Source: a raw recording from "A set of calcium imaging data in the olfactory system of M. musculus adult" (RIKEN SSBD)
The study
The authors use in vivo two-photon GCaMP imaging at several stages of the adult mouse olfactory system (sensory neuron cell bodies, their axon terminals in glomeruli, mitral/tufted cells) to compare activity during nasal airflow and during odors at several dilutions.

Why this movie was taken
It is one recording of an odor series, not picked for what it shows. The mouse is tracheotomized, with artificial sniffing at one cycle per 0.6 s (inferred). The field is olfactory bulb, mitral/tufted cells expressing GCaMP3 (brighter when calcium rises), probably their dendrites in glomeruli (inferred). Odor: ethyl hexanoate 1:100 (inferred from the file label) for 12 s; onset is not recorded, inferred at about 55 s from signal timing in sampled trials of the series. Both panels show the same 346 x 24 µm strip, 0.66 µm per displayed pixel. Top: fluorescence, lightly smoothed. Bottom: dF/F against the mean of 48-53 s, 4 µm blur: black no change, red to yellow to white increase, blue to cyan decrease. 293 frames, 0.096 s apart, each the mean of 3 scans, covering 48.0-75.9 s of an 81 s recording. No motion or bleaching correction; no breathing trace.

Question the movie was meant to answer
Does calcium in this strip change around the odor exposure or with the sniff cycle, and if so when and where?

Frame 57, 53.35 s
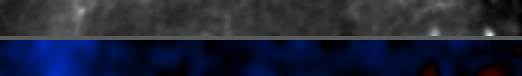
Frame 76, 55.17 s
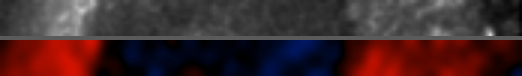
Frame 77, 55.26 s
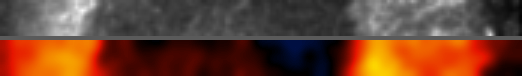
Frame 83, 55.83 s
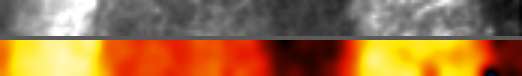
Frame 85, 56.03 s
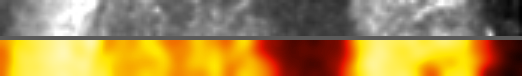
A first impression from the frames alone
The airflow swing of the first patch returns after odor at an earlier phase, close to the phase of odor-driven crests. Seen in the measured times: the patch peaked at 53.06 and 54.88 s before odor, then at 71.41 and 75.61 s after its swing came back. Stepping the pre-odor peaks forward at 0.6 s predicts about 71.7 s, so the swing is roughly 0.2-0.3 s early, and the patch now leads its neighbours instead of peaking with or after them. Stepping forward the wider zone's odor crest at 66.73 s gives about 71.5 s, nearer to the new timing. Inference: the restored rhythm may be driven differently from the pre-odor one. Residual odor may now act in the early inhalation phase, or recovered sensory axons may reach threshold sooner. Movement common to the strip should not shift one domain alone. Sniff phase is known from other work to vary with odor and concentration; a lasting shift in airflow-only timing after odor would be less expected.

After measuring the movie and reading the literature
After an odor, one glomerulus's airflow rhythm runs early
In one glomerulus-sized patch of mouse olfactory bulb that pulses with each puff of air through the nose, the pulse runs about a fifth of a second early for at least 8 seconds after an odor ends, in both trials examined, while three neighbouring areas nearly keep their timing.

Untested, first: there was no airflow trace, blank trial, other odor or axon imaging, so the cause is open, and residual odor in the nose is not excluded.

The left patch of the strip, a glomerulus-sized domain, brightens once per artificial sniff (0.6 s). After odor its rhythm comes back early. Relative to its own pre-odor phase, 14 of 14 late cycles over two trials are more than 0.1 s early, against 0 of 20 before odor and 0 of 42 late cycles in the three neighbouring domains. The mean shift is -0.21 s and -0.22 s, a third of a cycle. The neighbours act as internal clocks. They are not perfectly still, moving by up to 0.04 s on average and 0.08 s in single late cycles, and the wide zone runs late during odor.

The raw strip reached me as three-scan averages, smoothed, with a fixed display range and a projection to domain means. These could not easily make the effect: all domains share them, odd and even frames agree, no patch pixel clips in the compared epochs, and both panels agree. A synthetic unshifted rhythm on the patch's rising baseline gives no shift. In-plane motion is small; z-motion cannot be checked.

Two parts of the first account change. The new phase is not that of the neighbours' odor crests; it leads the right patch's by about 0.1 s and the wide zone's by about 0.2 s. And the shift begins with the odor: the patch's small odor-period modulation is already 0.33-0.35 s early, nearly antiphase, and part of this remains afterwards. Return is partial. It is clear from odor to late period in both trials, but weak within the post-odor period, and not significant by resampling in trial 19. Trial 19 starts with a normal phase, so recovery between trials is likely (inferred).

Signal level does not explain the timing: the patch is early while below, near and above its pre-odor level. A sum of the old rhythm and the odor-state rhythm does not fit. A local change of sniff-locked excitation and inhibition fits best, but altered sensory-axon timing or lingering odor are live rivals.

The nearest paper opened reports earlier mitral firing during excitatory odors (PMC7378796); another reports seconds-long inverted after-responses in mitral/tufted glomeruli (PMC13066794). What is left as new is the lasting shift of an airflow-only rhythm in one glomerulus. The probable source, Iwata et al. 2017, could not be read and may plot it. The claim covers one domain, one odor, one dilution, two trials.

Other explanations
1. Period change, gap or trigger shift: the other three domains show 0 of 42 late cycles more than 0.1 s early. About 2%.
2. Rising baseline or detrending: unshifted rhythm on the real baseline gives 0.00 s, injected -0.20 s is recovered; polynomial orders 1-6 agree. About 1%.
3. Display, clipping, averaging: no P1 pixel clipped pre or late; the bottom panel gives -0.217 and -0.235 s (same raw data, so not independent biology); odd and even frames give -0.217 to -0.248 s; no repeated frames. About 1%.
4. Movement: sniff-locked in-plane shift at most 0.11 px (0.07 µm), slow drift up to 0.37 px; z-motion not measurable. Interior columns of P1 all shift; edge columns shift less, as mixed borders would. About 4%.
5. Neighbouring or out-of-focus light: P1's late phase matches no neighbour; subtracting 0.5-1 of Z2 enlarges the shift; the dark strip moves the opposite way (+0.08 to +0.11 s, weak). About 2%.
6. Unchanged pre-odor rhythm plus a remnant of the odor-state rhythm: now tested. No positive mixture fits; it leaves 97% [89-100] and 85% [70-96] of the late vector unexplained. This assumes fixed phases for both parts. About 4%.
7. Residual odor in the nose: P4 and Z2 are back at or below baseline by 68-70 s, but P1 may be more sensitive. Untested, about 20%.
8. Sensory axons recovering from adaptation or block and reaching threshold sooner: untested, about 20%.

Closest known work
Nearest opened: PMC7378796: putative mitral cells fire earlier in the sniff during excitatory odor responses (206.7 vs 268.6 ms); putative tufted cells do not. Same: odor-evoked phase advance in bulb output. Differs: spikes, during odor, smaller; no post-odor airflow-only phase in the passages read.
PMC13066794 (passages): inverted OFF responses lasting seconds in mitral/tufted glomeruli. Same: lasting glomerular after-effect. Differs: response level; sniff/respiration/phase searches returned no timing analysis.
PMC4672005 (passages): mitral/tufted temporal profiles change with concentration and adaptation; during odor.
PMC6597857 (passages): inhalation-linked suppression, also to clean air.
PMC3432043 (passages): respiration-related patterns depend on membrane potential.
PMC3027679 (passages): nasal flow rate reshapes odor responses.
Iwata et al. 2017: probable source, not openable.
Left as new: the airflow-only rhythm of one glomerulus staying early for seconds after odor.

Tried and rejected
Rejected as causes: period change, ramp/detrending, multiplicative scaling, neighbour subtraction, in-plane motion, clipping, frame decimation, repeated frames, positive mixture of pre and odor rhythms. Rejected from the first reader: match to the neighbours' odor crests.
Corrected from my first version: P1 is about 25% above its pre level only at 73.5-76 s, not through the whole late window; Z2 does not keep its phase during odor; post-odor relaxation is weaker than I wrote; the mixture rival is now tested.
Not decisive: single-cycle drift (p 0.12 and 0.008). The 55.9-57.7 s phase has 2.5-4.2% of P1 pixels saturated and is not relied on. First-order calcium deconvolution keeps a 0.21-0.24 s shift. The motion part of a check failed and was rerun in a check.

